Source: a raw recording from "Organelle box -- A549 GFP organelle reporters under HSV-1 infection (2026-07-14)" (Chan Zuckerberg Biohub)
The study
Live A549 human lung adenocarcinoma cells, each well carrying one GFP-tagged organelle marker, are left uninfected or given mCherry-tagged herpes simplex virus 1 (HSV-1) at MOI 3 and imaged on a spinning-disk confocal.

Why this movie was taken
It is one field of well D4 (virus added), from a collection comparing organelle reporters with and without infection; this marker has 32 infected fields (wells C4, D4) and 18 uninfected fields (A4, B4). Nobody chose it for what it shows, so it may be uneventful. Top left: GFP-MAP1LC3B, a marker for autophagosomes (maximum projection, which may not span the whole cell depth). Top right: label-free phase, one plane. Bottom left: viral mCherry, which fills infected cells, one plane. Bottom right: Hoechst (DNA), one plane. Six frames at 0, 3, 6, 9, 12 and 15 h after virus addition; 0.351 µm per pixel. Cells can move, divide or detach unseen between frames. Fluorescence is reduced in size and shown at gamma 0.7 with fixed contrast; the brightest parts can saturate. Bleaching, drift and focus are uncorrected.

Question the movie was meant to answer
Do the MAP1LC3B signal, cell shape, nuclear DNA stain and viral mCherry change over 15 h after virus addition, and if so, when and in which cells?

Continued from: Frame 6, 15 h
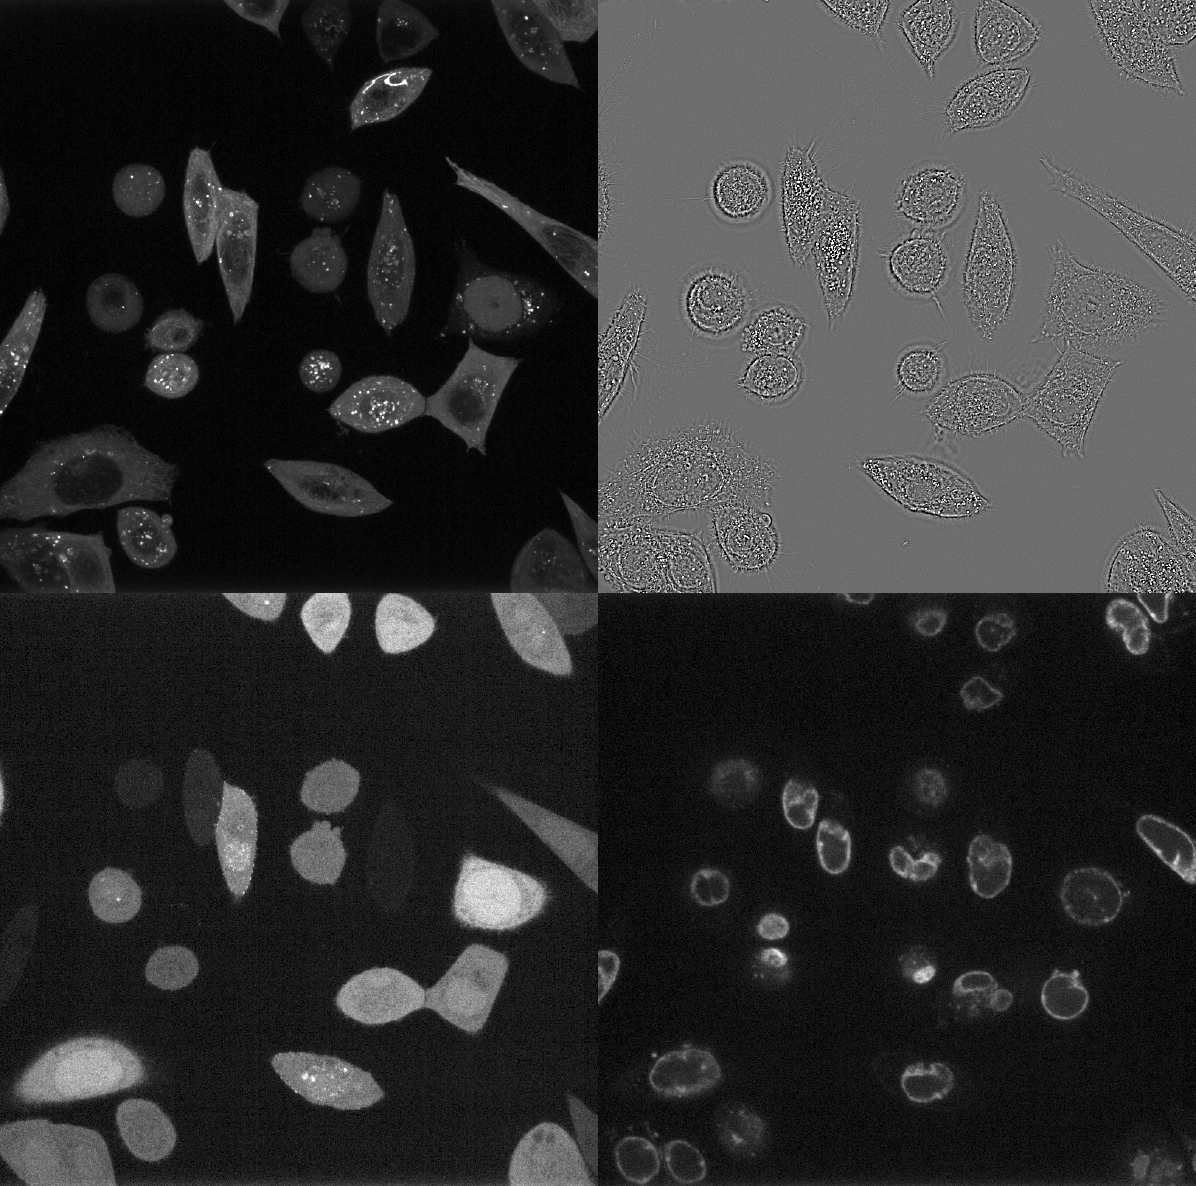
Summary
HSV-1 commandeers nuclear transcription and replication, so viral reporter accumulation can be followed beside host chromatin and autophagy. At 0 h these A549 cells held mostly diffuse LC3B with scattered puncta, and no viral mCherry was detectable. Two cells showed faint mCherry at 3 h, about eight at 6 h and about 18 at 9 h. Signal then deepened and late cells joined until only three traceable cells lacked it at 15 h, so expression was strongly asynchronous.

From 6 h, and widely by 9–15 h, chromatin formed rims and strands around dark spaces, probably because viral replication compartments displaced it, as in other cells (PMC6832731). LC3B puncta quietened at 3 h and brightened at 6 h, then became concentrated in weakly positive and negative cells, and the whole field dimmed by 15 h. Since puncta reflect formation minus lysosomal clearance, autophagic flux remains unknown. Cells retracted at 6 h, but several later respread while others were round at 15 h. One mCherry-negative cell was already blebbing with compact DNA at 0 h, so its damage did not begin with viral expression.

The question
The movie answers largely. Viral mCherry clearly rises (3–15 h), first in a left-margin cell that soon leaves view and in the spindle cell, then strongly in the right-hand spread and lower-left cells, and late in cells such as the LC3B-rich central cell. Chromatin clearly becomes rim-bound (about 60% of in-focus nuclei at 9 h and three quarters at 15 h), though a single Hoechst plane makes brightness unreliable. Cell cover of the field falls from about 41% to 26%, with shapes sometimes recovering. LC3B changes too: puncta are sparser in cells with more mCherry at 12–15 h, and diffuse signal drops by about a quarter from 9 to 15 h. In three uninfected fields from two wells, mCherry stays absent, rim-bound nuclei stay rare, cells spread and divide, and late LC3B stays nearly level. The 3 h puncta loss also occurs there, so it cannot be assigned to virus; the later changes probably can, although whether virus lowers puncta directly remains open.

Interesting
1. The right-hand spread cell holds diffuse LC3B in its widened nucleus at least threefold above the cytoplasm at 15 h. This could mean nuclear retention and loss of cytoplasmic LC3B. Similar cells occur in other infected fields, but occasional uninfected A549 cells also have LC3B-bright nuclei, and GFP-LC3 is nuclear-enriched in some uninfected lines (PMC2843706). The redistribution in this cell is clear, its cause uncertain. Optical sections, photobleaching recovery and endogenous LC3B staining would test it, using monoclonal antibody because polyclonals stain infected nuclei nonspecifically (PMC12294389).

2. The upper LC3B-rich cell has rim-bound chromatin by 12 h and a bright curved LC3B structure at 15 h, without clear mCherry. Infection may remodel nuclei before, or without, detectable reporter; the central cell did so at 9 h and turned positive by 12 h. Stress is an alternative. Confidence is moderate for chromatin, low for infection. ICP4 and ICP8 staining would test infection; correlative electron microscopy would identify the structure.

3. The spindle cell keeps bright mCherry specks from 6 to 15 h, and another elongated cell has them at 12–15 h, while most positive cells look largely smooth. Specks could be viral assemblies, reporter aggregates or mCherry in lysosomes, where it can outlast GFP. The specks are clear, their identity unknown. Capsid and LAMP1 co-staining would discriminate.

